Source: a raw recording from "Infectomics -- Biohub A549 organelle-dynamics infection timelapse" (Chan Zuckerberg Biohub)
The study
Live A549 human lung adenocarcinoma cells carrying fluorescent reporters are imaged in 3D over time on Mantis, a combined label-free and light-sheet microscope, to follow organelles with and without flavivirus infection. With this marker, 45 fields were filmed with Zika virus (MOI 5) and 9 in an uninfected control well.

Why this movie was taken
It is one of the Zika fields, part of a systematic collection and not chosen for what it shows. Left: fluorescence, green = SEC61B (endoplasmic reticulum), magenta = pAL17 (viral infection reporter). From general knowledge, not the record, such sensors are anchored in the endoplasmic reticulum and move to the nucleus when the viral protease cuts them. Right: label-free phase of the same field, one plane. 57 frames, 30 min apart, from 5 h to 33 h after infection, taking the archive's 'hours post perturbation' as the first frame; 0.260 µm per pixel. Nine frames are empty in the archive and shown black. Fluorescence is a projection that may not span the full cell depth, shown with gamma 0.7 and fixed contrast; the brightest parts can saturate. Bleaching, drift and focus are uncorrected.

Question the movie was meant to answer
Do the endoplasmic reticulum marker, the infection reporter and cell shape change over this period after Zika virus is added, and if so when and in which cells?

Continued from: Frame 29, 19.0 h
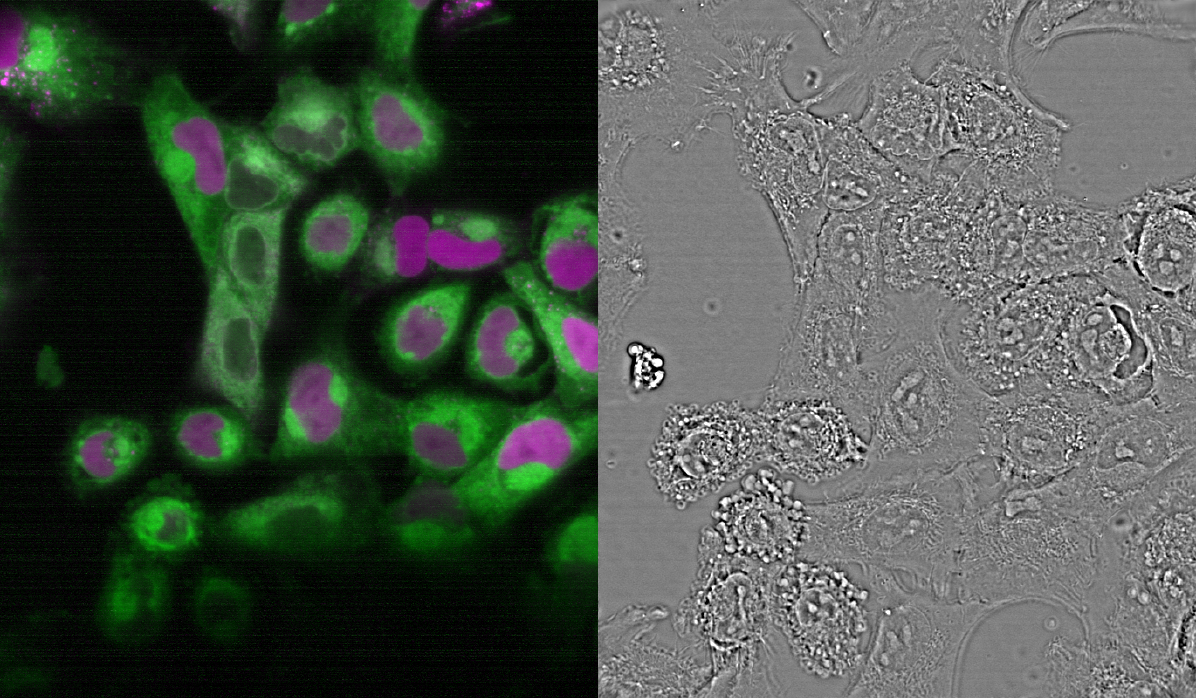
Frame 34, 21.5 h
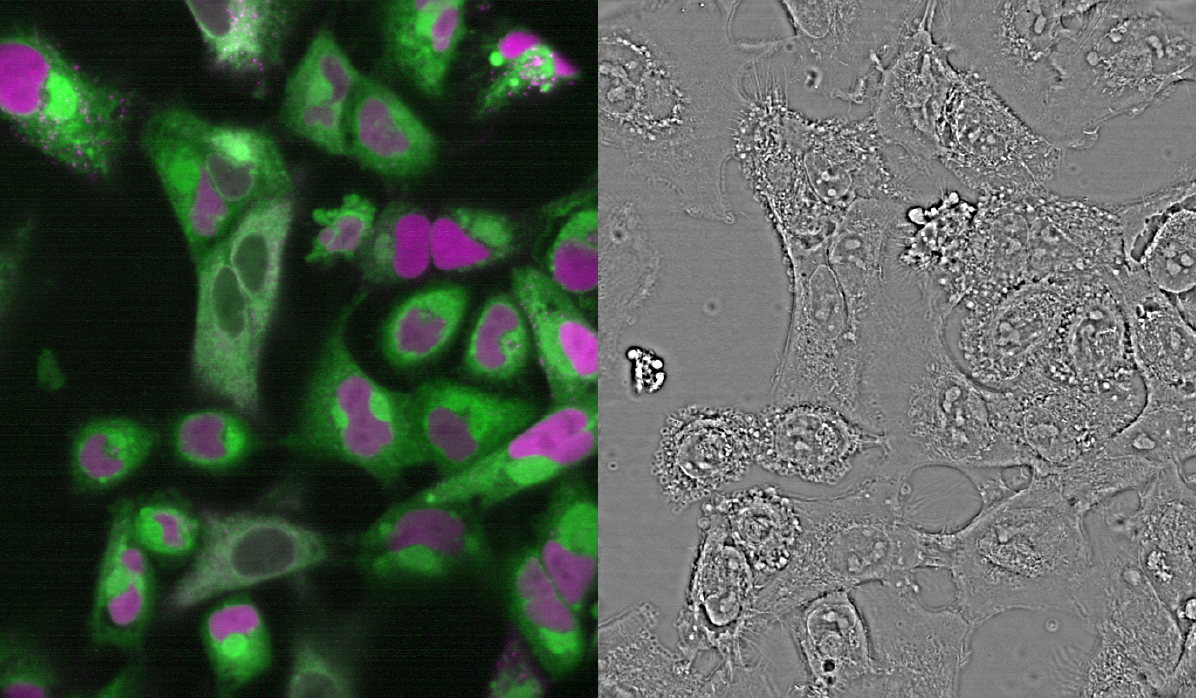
A low-reporter cell now converts in view, another clear case of reporter moving within one cell. In the upper centre, the cell with the lobed nucleus starts at 19.0 h with reporter spread over its ER and little in its nucleus. By 20.0 h its nucleus is gaining reporter, and by 21.5 h its cytoplasm has lost about a third of that signal: the nuclear-to-cytoplasmic ratio rises from about 0.6 to 1.4 within two and a half hours. Redistribution within one cell fits protease release from the ER better than higher expression. The unconverted neighbours keep reporter on the ER and nuclear rim.

Beside the narrow reporter-rich pair, a reporter-positive cell that was still spread at 21.0 h is shrunken and covered in ER-containing blebs at 21.5 h. Such abrupt contraction is probably the start of death, perhaps virus-induced, but recovery is possible: lower-left blebbing cells again smooth and respread.

The central cell's ER masses now pinch its nucleus into an hourglass. The right-hand cell's phase crescent closed by 19.5 h, as its neighbour's cleft did earlier, which fits a transient gap or fold rather than a lasting vacuole. The lowest cells' signal also returned by then, confirming an imaging fault.

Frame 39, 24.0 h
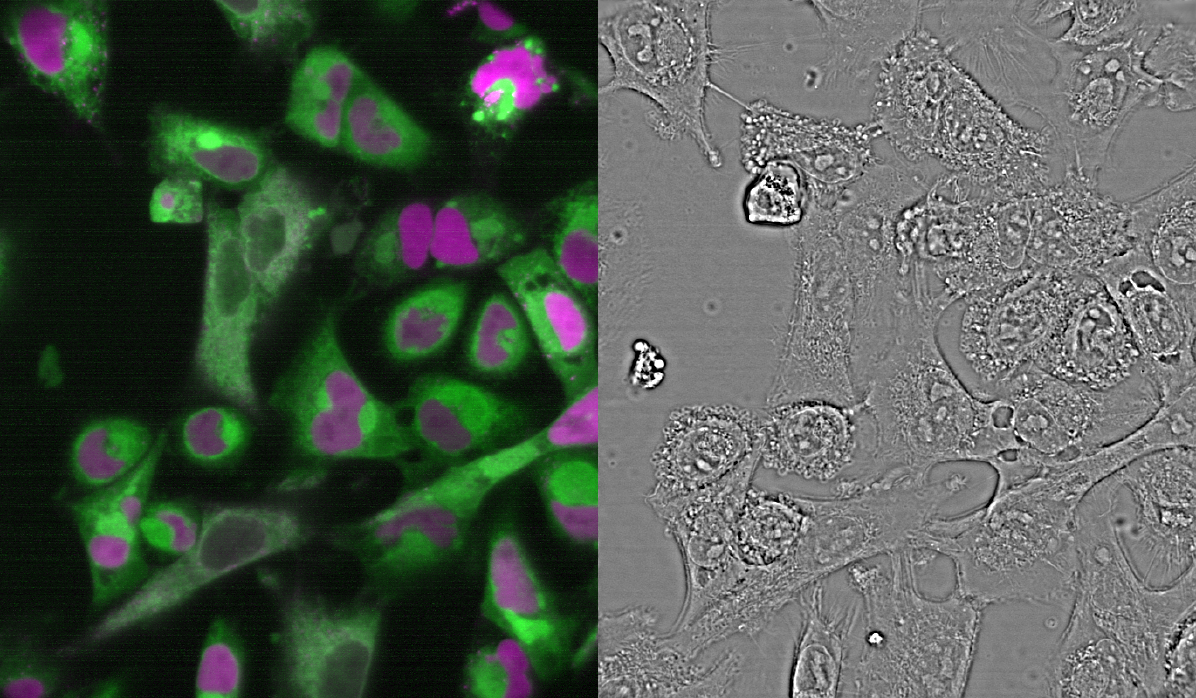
Infected-looking cells are now dying, and the blebbing cell beside the narrow reporter-rich pair did not recover. It loses its nuclear reporter by 22.0 h while SEC61B stays in its blebs, and by 24.0 h only faint remnants are left. A soluble cleaved fragment probably leaked through failing membranes while ER-anchored protein was retained.

A second reporter-positive cell, in the upper left, develops a smooth swelling at 22.0 h, blebs violently by 22.5 h, then shrinks to a compact body with a small reporter-filled remnant. This sequence resembles apoptosis, though caspase activity was not measured.

Its neighbour converts meanwhile: it already had a dense ER mass at 21.5 h, and its nucleus gains reporter by 24.0 h. Here, ER condensation preceded detectable nuclear release.

The bright right-edge cell gains dark SEC61B-free holes that persist from 22.5 h, probably vacuoles. The paired elongated cells stay low in nuclear reporter, and lower-left blebbers respread, so blebbing alone does not predict death.

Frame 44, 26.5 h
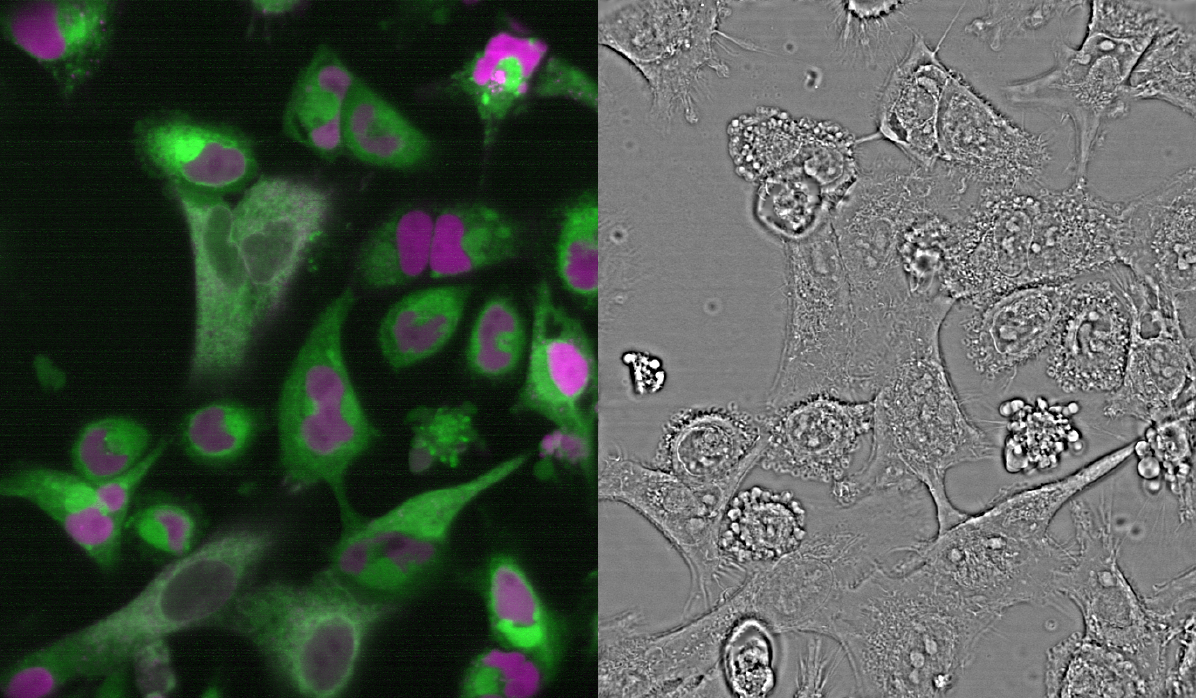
Death now spreads to more converted cells, and it is fast. The cell beside the one with the hourglass nucleus was flat at 25.5 h, with a dense ER mass pressed against its reporter-containing nucleus. By 26.0 h it has contracted and blebbed, and by 26.5 h SEC61B is left in scattered fragments and almost all nuclear reporter is gone, so its nucleus and plasma membrane have probably failed. A right-edge cell with a rounded ER mass follows: its nucleus turns lumpy at 26.0 h, and by 26.5 h it is a cluster of reporter-containing blebs. Both resemble apoptotic collapse followed by leakage, probably virus-induced, though caspases and viral proteins were not measured.

Slow ER condensation thus preceded abrupt death here, but does not time it: other condensed cells survive, including the heavily knobbed lower-left one. The earlier upper-left dead remnant has lost nearly all its fluorescence. Its converted neighbour packs more ER beside its nucleus and becomes coarsely vesicular or blebbed in phase.

The paired elongated cells and lower low-reporter cells keep diffuse ER, and none has clearly converted. In the broader lower cell, though, nuclear reporter has crept up by about 30% since 25.0 h, possibly the start of conversion.

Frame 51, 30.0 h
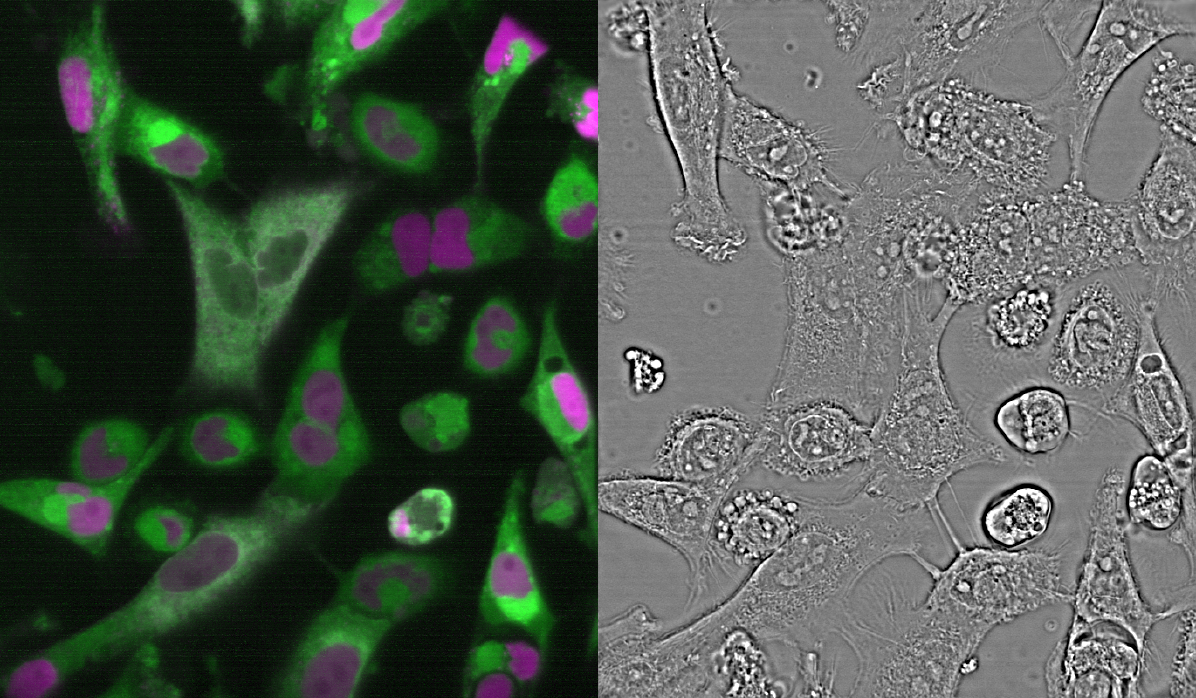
Death among converted cells now outpaces division, while conversion reaches cells that had held out. The left cell of the upper-centre pair collapses into blebs by 27.0 h, as does the long spindle cell at lower centre. A kidney-nucleus cell at right centre stays flat until 28.0 h, rounds by 29.0 h and is a faint, blebbed remnant by 29.5 h, having lost its nuclear reporter.

Some corpses swell from bleb clusters into smooth balls with SEC61B retained, probably secondary necrosis after apoptosis-like collapse. The spindle's corpse acquires a reporter patch at 27.5 h, just after a free reporter-rich body appeared beside it. That body may be the spindle's own nucleus rejoining it, since a reporter-bright nucleus lay at its far end before slipping out of view, but the link was not followed.

The two lower low-reporter cells gain nuclear reporter at different times. The broader one converts first: its nuclear-to-cytoplasmic ratio rises from about 0.8 to 2.2 as its cytoplasm loses nearly half its reporter, fitting late protease cleavage. The more elongated one begins only after 28.5 h, reaching about 0.9 with little cytoplasmic loss yet. The paired elongated cells still exclude it. The bright right-edge cell's hole, now also round in phase, supports a vacuole, yet this cell survives.

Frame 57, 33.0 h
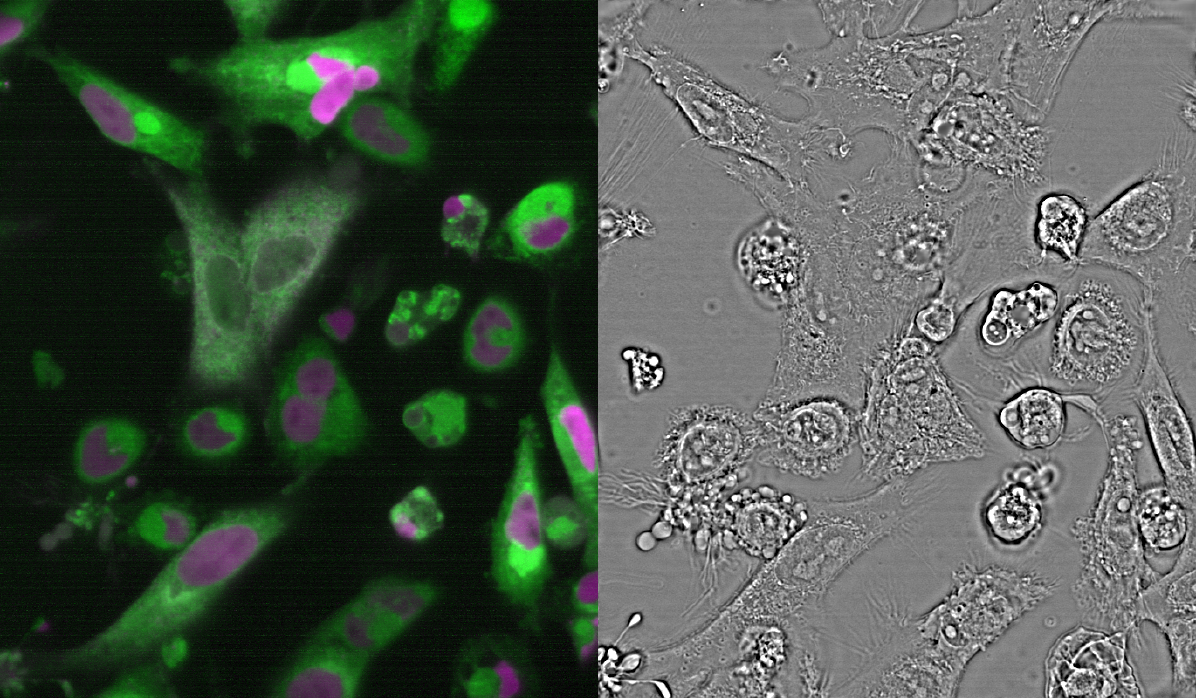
Converted cells keep dying through the final three hours, while the few unconverted ones survive. The right-hand cell of the narrow reporter-rich pair breaks into blebs by 30.5 h; its partner keeps a full nucleus until 32.5 h, and the small reporter-rich body nearby at 33.0 h is probably its remnant. A lower-left cell with dense ER shrinks at 32.0 h and is scattered fragments by 32.5 h. The bottom-left cell rounds at 32.0 h and bursts just as fast. I see no division in this interval.

Conversion is not immediately lethal: the upper-left cell rounds its ER into a compact ball that shifts to the other side of its nucleus as the cell elongates, and a bright upper cell spreads despite a deeply lobed nucleus. The elongated lower cell converts fully: its nuclear reporter nearly doubles and its nuclear-to-cytoplasmic ratio goes from about 0.9 to 2 as its cytoplasm loses reporter relative to SEC61B, strengthening the case for late cleavage.

The paired elongated cells keep reporter on diffuse ER and around dim nuclei, so they are probably uninfected or resistant. Two uninfected control fields are still dividing over these hours, with no comparable wave of blebbed corpses. The asynchronous conversion and death therefore probably reflect Zika, though viral proteins were not stained.

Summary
These A549 cells began as a spread, motile and dividing patch. SEC61B marked ER throughout the cytoplasm, and most pAL17 reporter lay outside the nucleus. Zika is known to replicate on ER membranes, where its protease would free such a reporter to enter the nucleus. From 5 to about 9 h, the cells mainly moved and divided. The first cell clearly shifted reporter from cytoplasm to nucleus between 8.5 and 10.5 h; from about 11 h others also concentrated ER beside the nucleus, and by 16 h many had converted. Conversion was asynchronous: one cell shifted between 19 and 21.5 h, and two others between 26.5 and 33 h. Mitosis continued alongside, including in a reporter-rich cell at about 12 h. From 21.5 h, converted cells contracted, blebbed and fragmented, often within an hour, and deaths became frequent after 26 h. Some dying cells lost nuclear reporter but retained SEC61B, probably through membrane leakage. At 33 h many converted cells were still attached, and an elongated pair remained unconverted.

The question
Yes, in most but not all cells. Reporter redistribution starts by 9.5–10.5 h, is joined by ER condensation at about 11 h, is widespread at 16 h and marked at 24 h. Across the field, reporter and SEC61B part company: their pixel correlation falls from 0.85 at 5 h to 0.3 by 16 h and about 0.2 after 19 h. A Zika field in another well falls similarly, while two uninfected fields, both from one control well, stay above about 0.6. A similar dengue-cleaved sensor enters nuclei from about 8 h [PMC9640912]. The best evidence for cleavage here is redistribution within single cells: the elongated central cell at 8.5–10.5 h, the lobed cell at 19–21.5 h, and the broader and elongated lower cells at 26.5–30 and 28.5–33 h. The two narrow cells that looked nuclear at 5 h had nuclear-to-cytoplasmic ratios of only 0.6–0.7, as in a similar control cell; they converted from about 13 h and exceeded 3.4 by 21.5 h. Cell shape changes last. Blebbing is not specific, since uninfected daughters also bleb after mitosis, but lasting collapse begins at 21.5–22.5 h and is common by 33 h, with no comparable wave in the controls. The elongated pair keeps diffuse ER and dim nuclei. Attribution to Zika is therefore likely, though not shown cell by cell without viral staining.

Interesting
First, ER condensation and reporter release can separate. One upper-left cell had a dense ER mass before its nucleus filled, whereas the elongated central and lower cells gained nuclear reporter while their ER stayed fairly diffuse. This could reflect different viral loads or reporter levels. I am moderately sure of the order; staining NS3 and double-stranded RNA after live imaging, with a cleavage-dead reporter, would test it.

Second, the unconverted elongated cells are the sisters born at about 16 h, and they stayed alike among converted neighbours. They may share an antiviral state, lack of infection or poor sensor response; type I interferon strongly restricts Zika in A549 cells [PMC7290589]. The persistence is clear, the cause is not. Lineage tracking with viral RNA and interferon-response staining would separate these.

Third, the compact ER mass deeply indents nuclei and can change sides, yet several such cells survive. Kidney-shaped nuclei also occur in the uninfected field, but there the juxtanuclear ER still carries reporter; in converted cells it is dense and has lost it. In astrocytoma cells, Zika builds a compact ER compartment beside a bean-shaped nucleus, and its organisation needs microtubules [PMC8699624]; elsewhere, movement of the replication sites did not [PMC10754076]. I am confident of the indentation but not the mechanism; live microtubule imaging with brief nocodazole, and electron microscopy, would test it here.

